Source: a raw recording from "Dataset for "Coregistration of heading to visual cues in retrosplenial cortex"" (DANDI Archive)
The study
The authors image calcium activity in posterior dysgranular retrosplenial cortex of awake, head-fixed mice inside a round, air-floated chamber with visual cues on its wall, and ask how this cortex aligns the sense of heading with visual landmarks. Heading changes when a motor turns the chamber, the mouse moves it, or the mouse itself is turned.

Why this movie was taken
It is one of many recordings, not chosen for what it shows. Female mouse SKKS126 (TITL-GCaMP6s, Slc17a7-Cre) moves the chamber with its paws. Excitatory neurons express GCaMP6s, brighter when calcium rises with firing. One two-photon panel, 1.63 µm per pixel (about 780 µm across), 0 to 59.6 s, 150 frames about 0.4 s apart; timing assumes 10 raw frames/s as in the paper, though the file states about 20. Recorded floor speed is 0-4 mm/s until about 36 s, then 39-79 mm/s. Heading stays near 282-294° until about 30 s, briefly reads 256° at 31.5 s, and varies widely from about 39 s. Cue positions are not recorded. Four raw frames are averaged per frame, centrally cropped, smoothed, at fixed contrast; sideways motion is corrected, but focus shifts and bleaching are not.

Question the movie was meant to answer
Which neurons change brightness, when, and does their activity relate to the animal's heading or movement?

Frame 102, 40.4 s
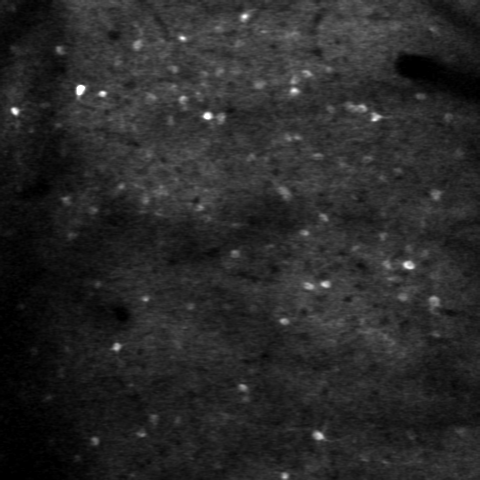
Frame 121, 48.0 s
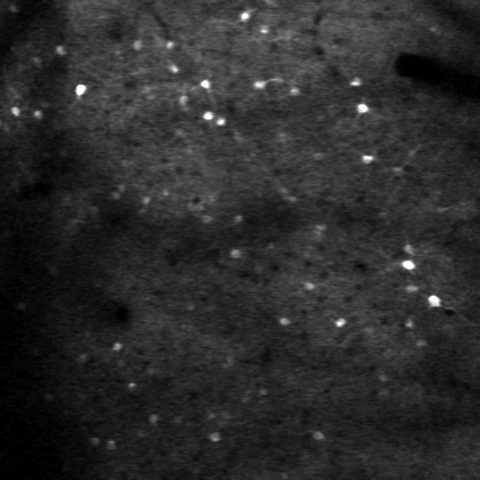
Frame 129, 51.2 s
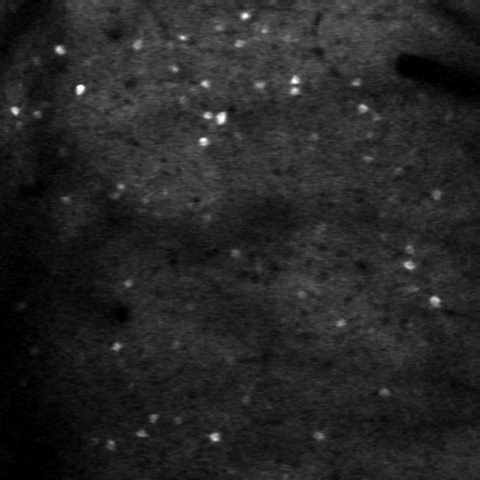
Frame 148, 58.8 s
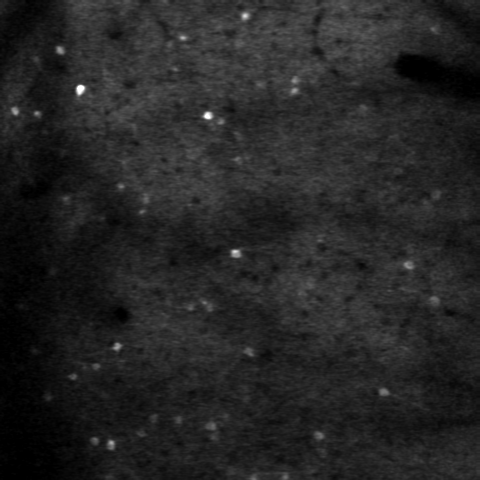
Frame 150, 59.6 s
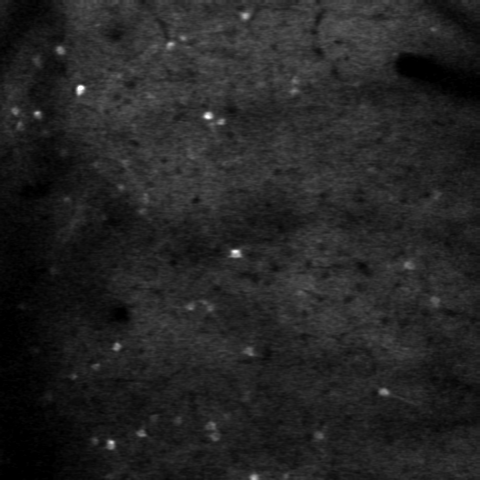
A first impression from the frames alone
A multi-cell active pattern returns about 7 s later during movement, separated by a different pattern that also returns. At 45.6-48.0 s a scattered set is lit: two somata above the left-of-centre pair, both members of that pair, an upper-right soma, a soma just below the centre with a fainter one above it, and several lower-right cells. Much of this set is dim or replaced at 50.8-52.4 s, when the stacked pair and a soma below the left-of-centre pair dominate. At 54.4 s most of the first set is visible again in the same places. At 56.0-57.6 s the stacked pair and right-hand cells of the second set return, and by 58.8-59.6 s the centre soma is bright again. Known: in a heading-coding network, revisiting a heading should bring back a population pattern even when single cells are unreliable. Inference: the A-B-A-B alternation could be repeated headings or views as the mouse turns the chamber. The notes judged tuning mainly cell by cell, so a population-level recurrence may carry more information. Alternatives are recurrent assemblies independent of heading, arousal alternation or repeated brain motion. Match is imperfect: two right-hand cells bright at 47.6 s are missing at 54.4 s, and the soma below the pair does not return at 56.0 s.

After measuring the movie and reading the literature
Two brain-cell patterns alternate as mouse turns
In one 14-second stretch while a head-fixed mouse pushed its chamber around, about half of one scattered group of retrosplenial neurons and two thirds of another lit up in turn, twice, but the coarse heading record does not show that each group marked one facing direction.

What could not be done comes first. Whether each pattern marks a heading needs full-rate tracking over the whole session, with speed, place and turning velocity as competitors. Only 14 headings cover the moving period, often more than 90 degrees apart, so the cause remains untested.

What is seen is one episode. Cells lit at 46-48 s gave way to others at 50-52 s; 15 of 28 of the first group came back at 53.6-54.8 s (6 did the reverse), and 17 of 25 of the second at 56.0-57.6 s (1 did the reverse). The cell-by-cell change repeats at r=0.39, beyond 1000 time-shifted surrogates, and a full window search gives 0.45 against at most 0.19. Sliding the same windows along the movie gives at most 0.14 before movement began. The windows were chosen after looking, and absolute pattern similarity is low (0.24 and 0.17).

Some measurements weaken it. With freely placed windows, recurrence beats the shift null in 14 of 15 windows of the other five movies, and at rest in this one. A mostly still mouse shows it strongly and also passes the fixed spacing at 3 positions. Returning patterns are thus not a signature of turning. Background away from all measured somata repeats the alternation faintly (0.17-0.27), which neuropil or focus could cause, although dark-spot depth does not alternate and in-plane drift is at most 0.4 px.

The motor-turn movie of the same field allowed a cross-test. Its fluorescence templates decode held-out turns (37.5 degrees against 94.6, p=0.01), and at one lag carry to the voluntary movie (14.5 degrees), with p=0.036-0.071 after lag choice. Other lags and deconvolved activity fail, and the misses fall around the second A episode. Headings near both B episodes are alike (169 to 71, 175 to 25 degrees); those near the two A episodes are nearly opposite (203/166, 325/24). Neither group has significant rotation tuning (p=0.98 and 0.09).

I judge heading or view the likeliest single driver, at 40%, with speed or arousal, heading-independent assemblies, symmetric views or place, and focus all open. Repeated population sequences during locomotion are known in this cortex (PMC5557927), and heading cells in this very preparation are published (PMC10082791). What remains is one partial, well-measured example without a demonstrated cause.

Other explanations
1. Speed, gait or arousal (25%). For: 3-s speeds are 42 mm/s at 45-48 s (A1), 79 at 48-51 s, 50 at 51-54 s, 57 at 54-57 s (metadata), so B leans to faster bins; recurrence occurs at rest and in a still mouse. Against: background-brightness regression does not weaken it. Bins too coarse to test.
2. Assemblies independent of heading (15%). For: recurrence in other movies and at rest; A cells covary at rest (0.24). Against: B cells do not at rest (-0.01), neither set is opposed in motor rotation (A 0.02, B 0.00, across 0.01), and this spacing peaks at 0.14 at rest.
3. Place in the chamber or two-fold symmetric view (10%). For: A1 and A2 headings are nearly opposite. Against: no second-harmonic tuning of A cells (p=0.48). Cue layout and position not available.
4. Focus shift (10%). For: with all ROIs masked by 6-12 px, background still repeats the alternation, r=0.17-0.21, and dark static spots 0.22-0.27. This could be neuropil or focus; I cannot separate them fully. Against: dark-spot depth does not alternate (12-px mask: 0.221, 0.219, 0.217, 0.215), the background r is below the somatic 0.39, and the effect spans every field half.
Selection of windows: addressed by the full search and the sliding template, not by independent data.

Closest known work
PMC5557927 (opened in passages): retrosplenial cells in head-fixed mice fire in repeated sequences during movement, with population-vector correlation matrices. Same: patterns return during locomotion. Differs: belt position over laps, not voluntary turning.
PMC10082791 (opened in passages): same preparation, heading tuning and decoding. Differs: no recurrence episode in what I read.
What is left as new: one example of two partial patterns returning within 14 s of voluntary turning, cause unknown.
Abstract openings only: PMC9761682, environment symmetry and multidirectional tuning; PMC8823706, angular head velocity; PMC7064342, landmarks.

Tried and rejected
Similarity against heading difference (pairs at least 4.5 s apart): nothing here (r -0.11 to 0.16) and nothing clear in SKKS125; the motor movies, meant as positive controls, gave the wrong sign (0.02 to 0.18), so the null result does not count.
Similarity by lag: a broad excess at about 6-10 s rather than a clean period; local maxima near one full turn in 2 of 3 motor movies, absent in rec_16005722.
Smoothed-block maximum on fluorescence failed (p=1.0); top-40 mean and deconvolved versions passed.
The shift null breaks all coordination, so passing it does not show heading coding.
Processing: four-frame averaging and 0.7 px smoothing blur time and space but cannot by themselves make two groups alternate (inference); slow calcium decay cannot re-brighten cells. Rigid correction leaves focus changes. The 60 s excerpt of a longer recording limits the count to one episode. At the 20 Hz stated in the file all durations would halve.

